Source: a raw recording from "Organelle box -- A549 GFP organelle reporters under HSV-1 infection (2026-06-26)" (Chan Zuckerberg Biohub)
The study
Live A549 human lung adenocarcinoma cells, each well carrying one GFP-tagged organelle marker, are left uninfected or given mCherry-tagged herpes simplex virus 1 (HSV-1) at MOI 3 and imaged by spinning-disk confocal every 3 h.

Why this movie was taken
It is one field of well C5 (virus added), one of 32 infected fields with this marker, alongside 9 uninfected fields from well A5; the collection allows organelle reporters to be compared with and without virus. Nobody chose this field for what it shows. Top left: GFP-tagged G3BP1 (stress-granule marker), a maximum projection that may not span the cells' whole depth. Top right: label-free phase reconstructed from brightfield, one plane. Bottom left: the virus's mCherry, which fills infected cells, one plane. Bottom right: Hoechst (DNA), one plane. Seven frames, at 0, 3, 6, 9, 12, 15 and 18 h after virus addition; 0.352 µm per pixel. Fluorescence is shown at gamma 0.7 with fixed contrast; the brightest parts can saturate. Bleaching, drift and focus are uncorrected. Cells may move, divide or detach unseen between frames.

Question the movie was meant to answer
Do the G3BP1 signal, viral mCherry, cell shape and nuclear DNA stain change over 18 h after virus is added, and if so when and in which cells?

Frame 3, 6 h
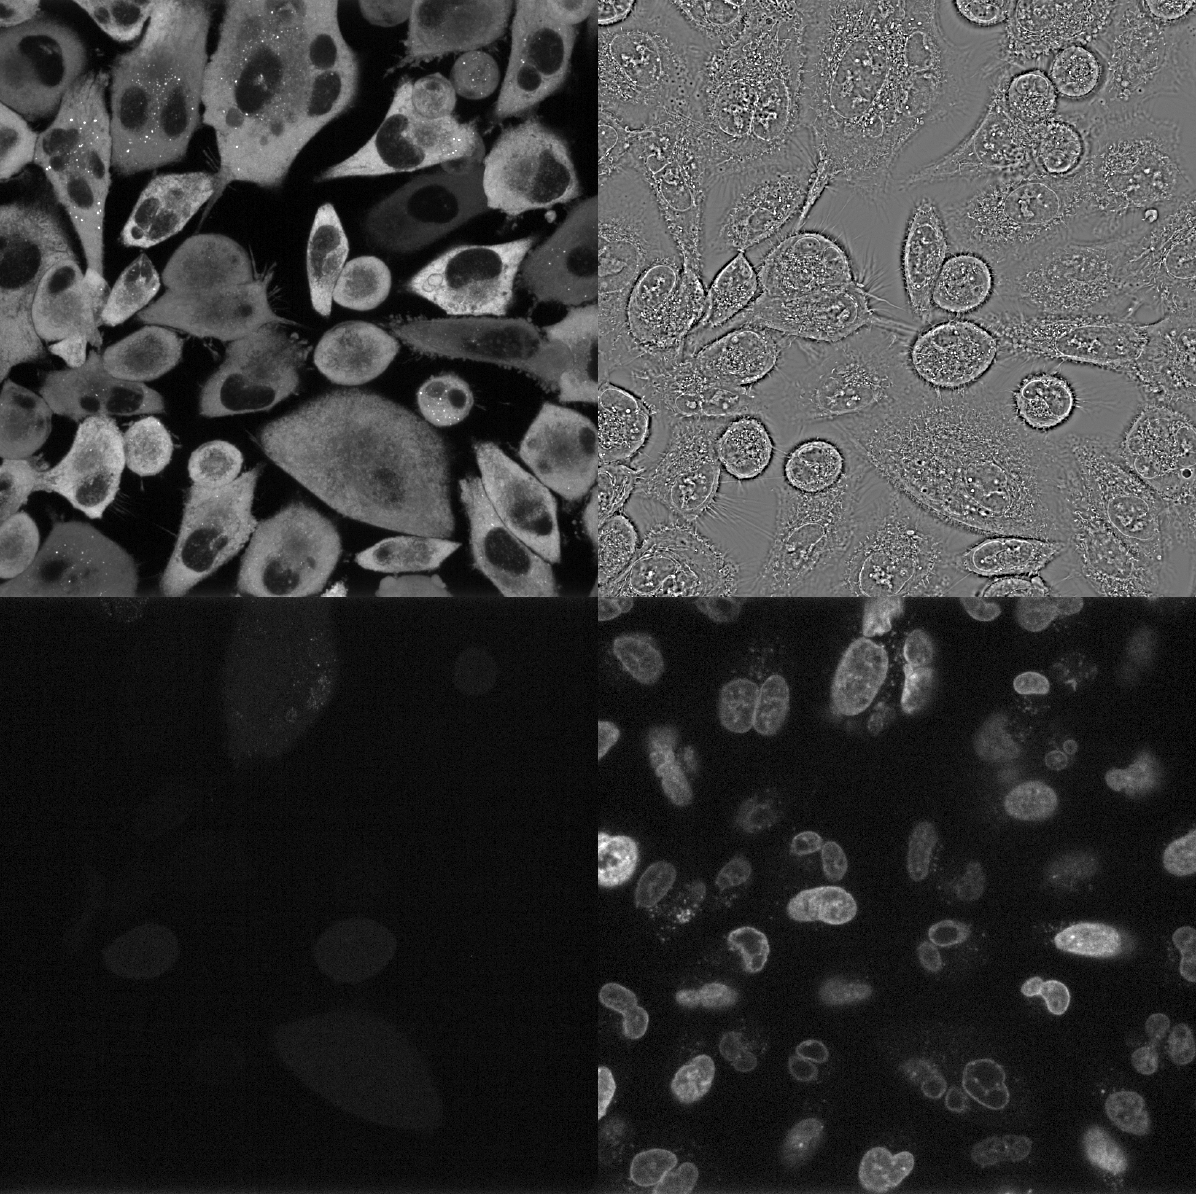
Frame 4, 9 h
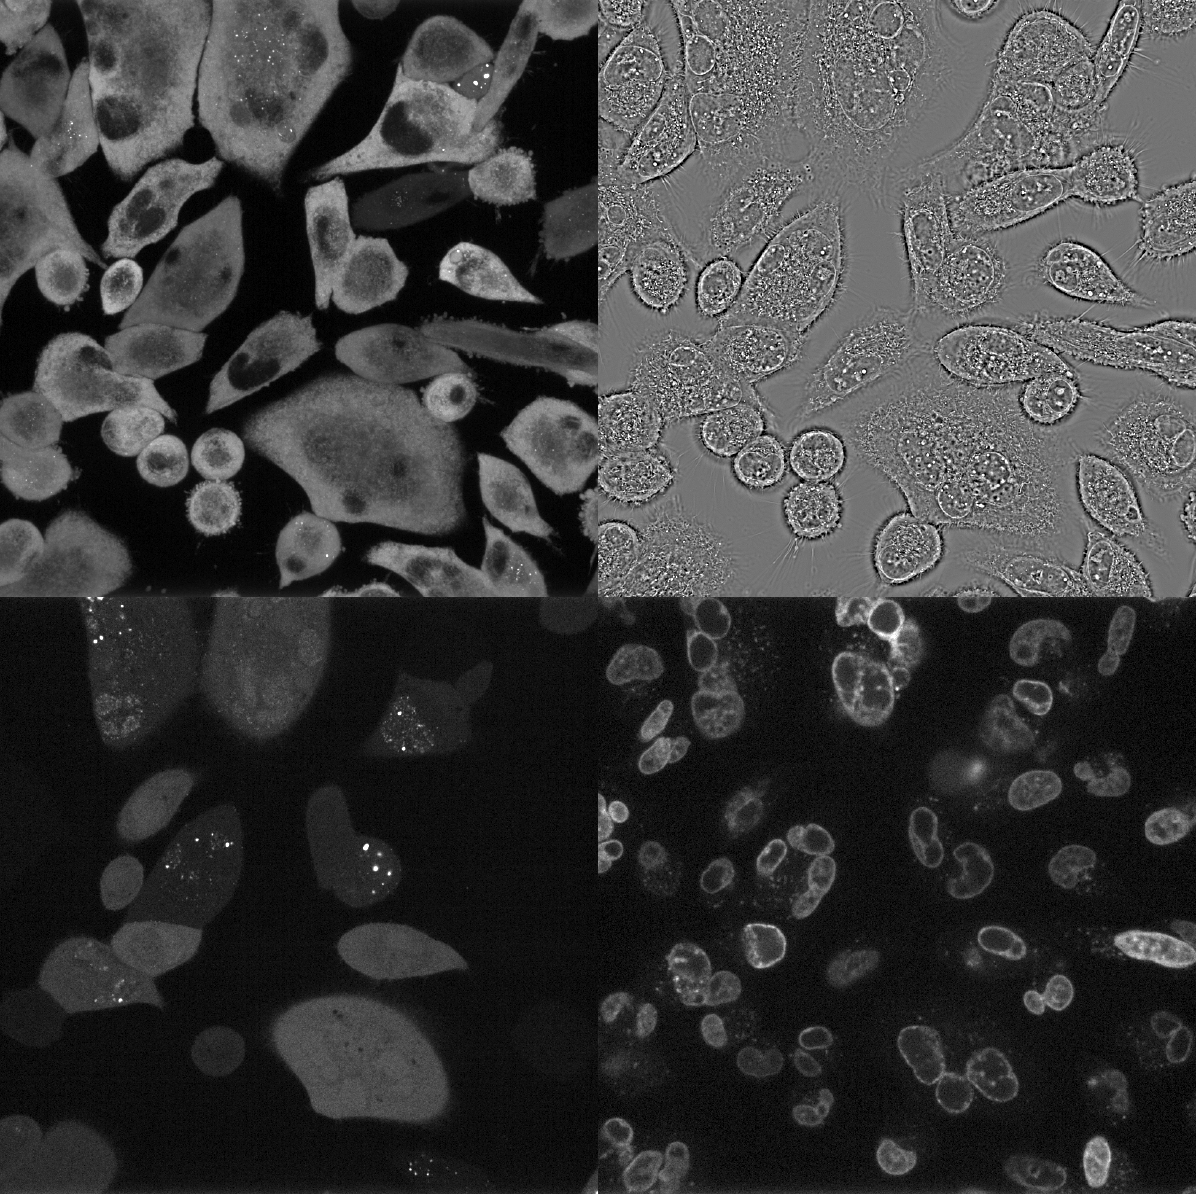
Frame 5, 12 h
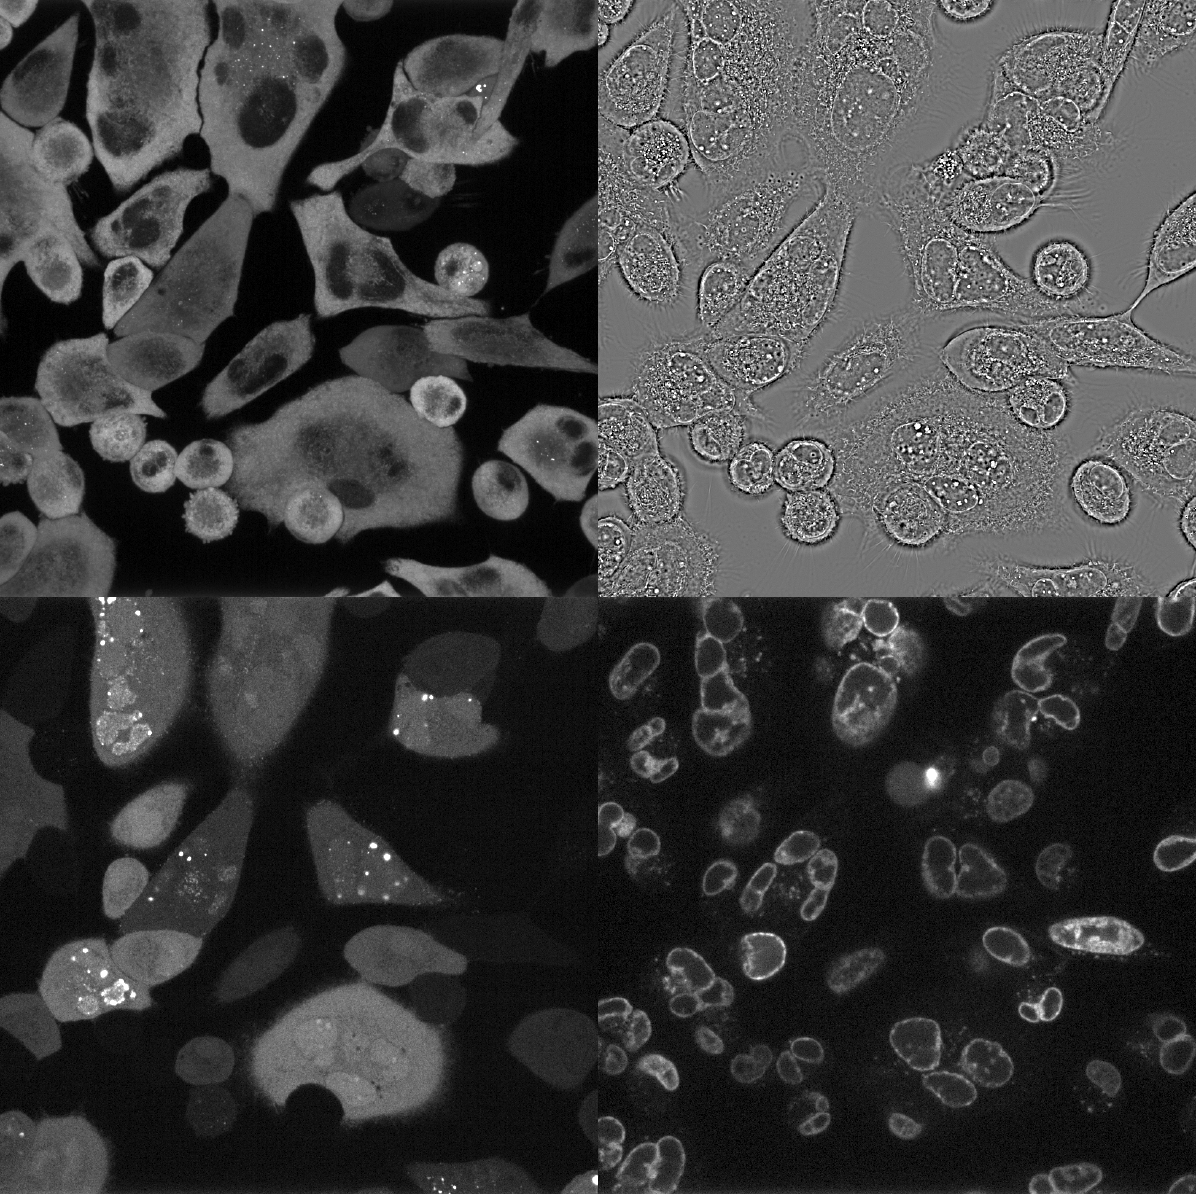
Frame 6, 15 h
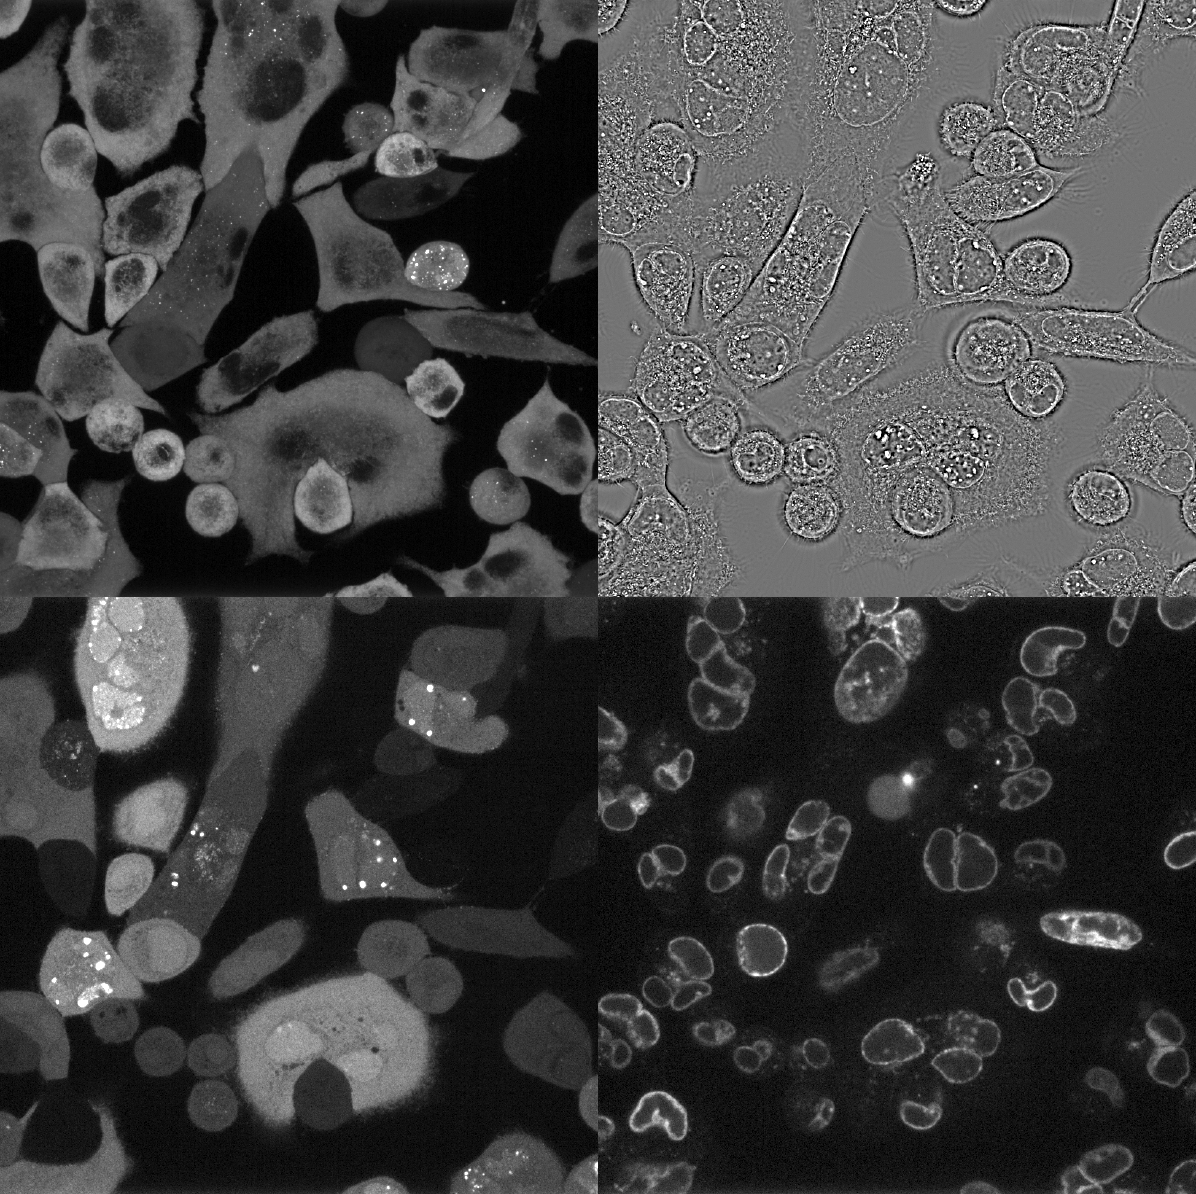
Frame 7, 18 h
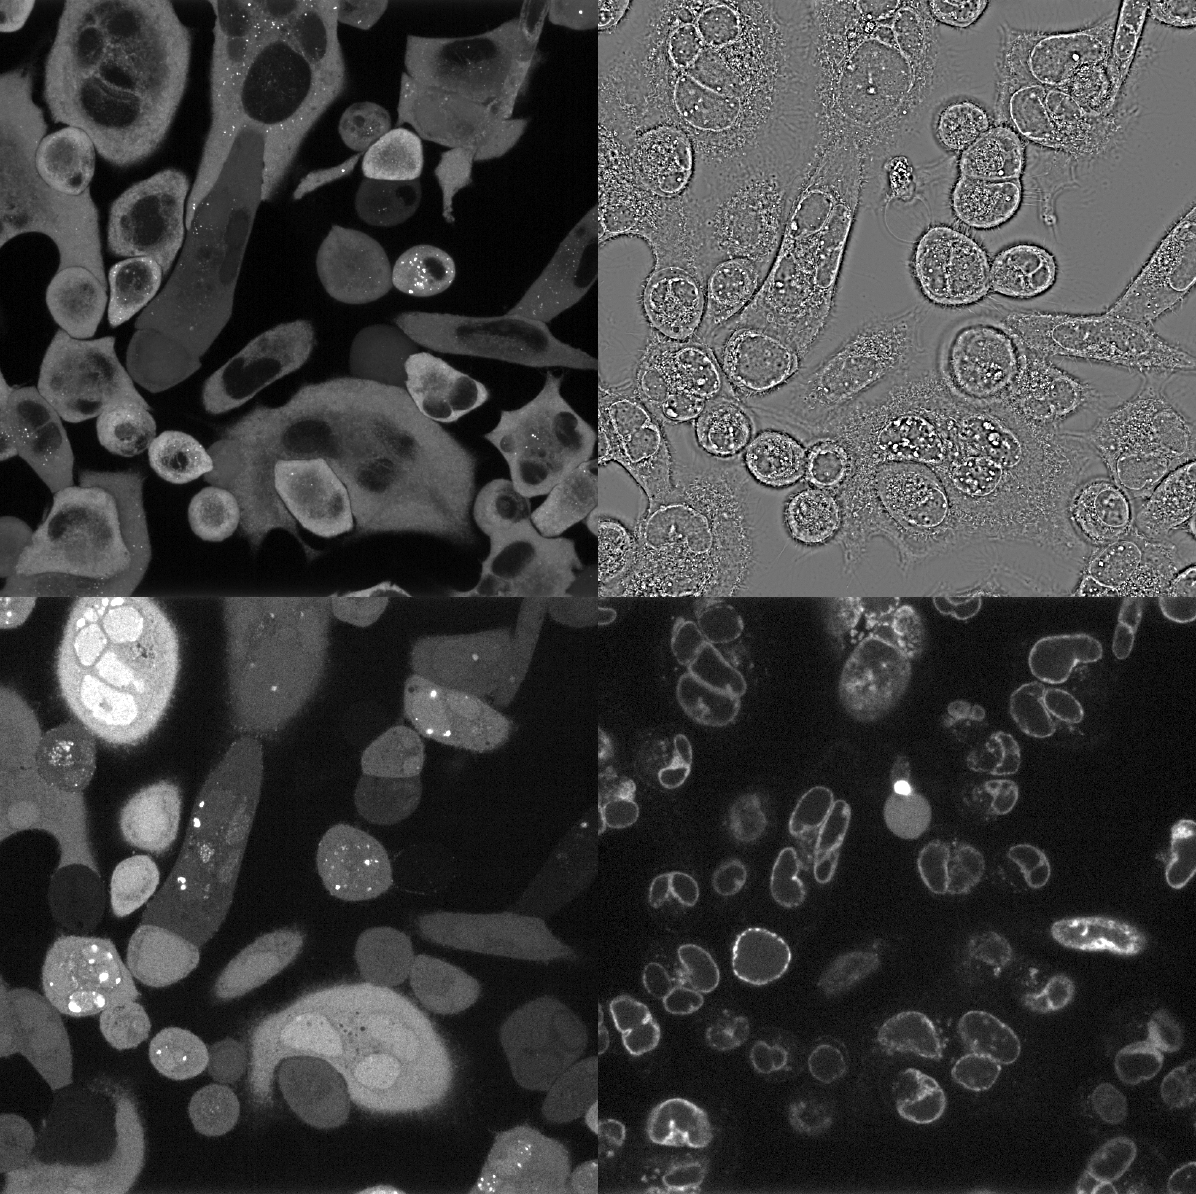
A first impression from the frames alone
Viral reporter changes from scattered specks to filling whole nuclei, while G3BP1 stays excluded. Seen: mCherry is weak with bright specks at 9-12 h, patchy over nuclei at 15 h, and fills nearly all nuclear profiles at 18 h, when this is the brightest cell in the field. G3BP1 voids remain sharp. Inference: general envelope rupture is unlikely. The reporter may be retained in replication compartments, carried as a viral fusion protein, or small enough to enter when G3BP1 cannot. The giant cell shows a weaker form of the same enrichment, so this may be a late stage that only some cells reach.

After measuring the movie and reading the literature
Viral red signal fills one cell's nuclei late
In one multinucleate herpes-infected cell the virus's red signal starts in chromatin-poor patches of the largest nucleus at 9 h and fills all four nuclear outlines by 18 h, while the stress-granule protein stays largely outside; avoidance of chromatin was seen in 132 of 210 measured nuclei at 18 h, but a steady late rise in nuclear signal was not general.

What cannot be tested here comes first: there is no replication-compartment or lamin stain, no z-stack or FRAP, no mCherry-only control, and the record names no construct. Where the reporter is can be seen; why it is there cannot.

In herpes infection, viral replication areas grow and push host chromatin to the nuclear rim. The upper-left multinucleate cell fits this. At 9 h its largest nucleus already holds mCherry in Hoechst-poor lobes, 2.1 times cytoplasm there, though Hoechst-rich parts are also 1.31 times (rho -0.56). By 18 h, 4 of 4 measured nuclei are filled, with N/C 1.48-1.62; clipping lowers these values. Total signal rises about tenfold, so much of the visual change is brightness. Dots coexist with the fill, and their loss at 18 h cannot be judged because of clipping. G3BP1 is low in all four nuclei at 18 h (0.12-0.24), but one nucleus read 1.12 at 12 h and 0.67 at 15 h. The mCherry step at the Hoechst rim argues against broad rupture. mCherry and Hoechst are single planes, so projection did not create the pattern, but focus changes could alter ratios.

The strongest repeat is spatial. mCherry avoids Hoechst in 132 of 210 nuclei at 18 h across four infected fields, against 29 of 210 in shifted images and 4 of 219 nuclei in one uninfected field. Nuclear enrichment above 1.3 is seen in 68 of 210 and does not rise steadily: 31, 34, 28 and 32% at 9, 12, 15 and 18 h. Linked nuclei rise between 15 and 18 h in 40 of 65, but between 12 and 18 h in only 13 of 29. So late filling describes this cell, not infected cells in general. Nor is G3BP1 exclusion universal: 17 of the 68 enriched nuclei have G3BP1 N/C above 0.9, possibly from projection overlap.

The likeliest cause is growth of replication compartments (85-90%). Whether the reporter is fused or bound is less certain, about 60%. Dots and nuclear filling resemble tagged VP26 (PMC3432071), and Halo-NLS is not enriched in replication compartments (PMC6522219). Against this, the record says mCherry fills cells, and Hoechst-poor areas have a median of only 1.27 times cytoplasm, above twice in 14 of 210, so free mCherry remains at about 35%.

No source paper exists. The nearest papers opened, PMC3432071 and PMC6832731, already describe nuclear filling by tagged capsid protein and enlarging compartments with chromatin marginalisation. Only the pairing with G3BP1 in A549 cells is left. Naming the construct is the decisive check.

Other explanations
1. Free mCherry entering through pores and kept out of chromatin and organelle-filled space; about 35%. For: the record's wording, median Hoechst-poor/cytoplasm ratio 1.27. Against: dots; stronger enrichment in a minority; Halo-NLS result.

2. Broad envelope rupture; under 5% in this cell. Against: sharp mCherry step at the Hoechst rim and G3BP1 N/C 0.12-0.24 at 18 h. Not tested: small leaks, since G3BP1 is large and RNA-bound. In other cells G3BP1 is not always excluded: of 68 nuclei with N/C >1.3 at 18 h, 39 have G3BP1 N/C <0.6 but 17 have >0.9. Overlapping cytoplasm in the GFP projection or poor segmentation may explain these, but this was not shown.

3. Display, plane or segmentation artefact as main cause; under 5% for this cell. mCherry and Hoechst are single planes, not projections or averages. Clipping hides dots at 18 h, but 9-15 h patterns are mostly unclipped. A focus or height change between frames could alter N/C and is not excluded. For the population, merged nuclei matter, yet among solid outlines (>0.93) the counts are similar: 42/112 N/C >1.3, 74/112 rho < -0.3.

4. A late state reached by a subset. Mixed: N/C rises 15 to 18 h in 40/65 linked nuclei (p=0.011) and 9 to 12 h in 20/28 (p=0.016), but not 12 to 18 h (13/29, p=0.97); weak link with brightness (rho 0.17). Nuclei of one cell are not independent, so p values are generous.

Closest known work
Nearest: PMC3432071 (opened: passages and a 12,000-character section): HSV-1 with fluorescently tagged VP26. Same: mainly nuclear tagged protein, grainy filling of nuclei, nuclear aggregates, regions close to ICP8. Differs: Vero cells, fixed time points, known construct, no G3BP1.

PMC6832731 (opened, passages; abstract): HSV-1 EYFP-ICP4 with Hoechst, live; replication compartments enlarge and chromatin marginalises. Differs: known replication-compartment reporter; Vero and B cells.

PMC6546242 (opened, passages): review; compartments grow, move and coalesce.

PMC6522219 (opened, passages): Halo-NLS is not enriched in replication compartments, DNA binders are. Differs: cell and time (5 h).

PMC7948757 (opened, passages): staged single-cell HSV-1 infection; its mCherry is on gC or gM, in cytoplasmic membranes, unlike here.

PMC5977239 (opened, passages): HSV-2 VP26-mNeonGreen, nuclear and cytoplasmic fluorescence.

PMC5378911 (opened; my terms found no passage; abstract only): chromatin marginalisation.

Left as new: only the pairing with a GFP-G3BP1 reporter in A549 cells, which is descriptive.

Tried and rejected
- Automatic segmentation merges touching nuclei in this cell, so hand-placed patches were used for it.
- The 12 h patch ratios are reported but not used.
- "Specks vanish at 18 h" is unreadable: 8.9% of the crop is clipped.
- A steady rise of nuclear enrichment across the population: not found (31, 34, 28, 32% above 1.3 at 9, 12, 15, 18 h).
- Chance or image-wide gradients as the cause of the mCherry/Hoechst anti-correlation: rejected by shifted images (29/210) and uninfected nuclei (4/219). Edge blur is not the main cause: with deeper erosion 117/195 remain below -0.3.
- Bleed-through from GFP or Hoechst: rejected, mCherry is opposite to both in the nucleus and absent in the uninfected field.

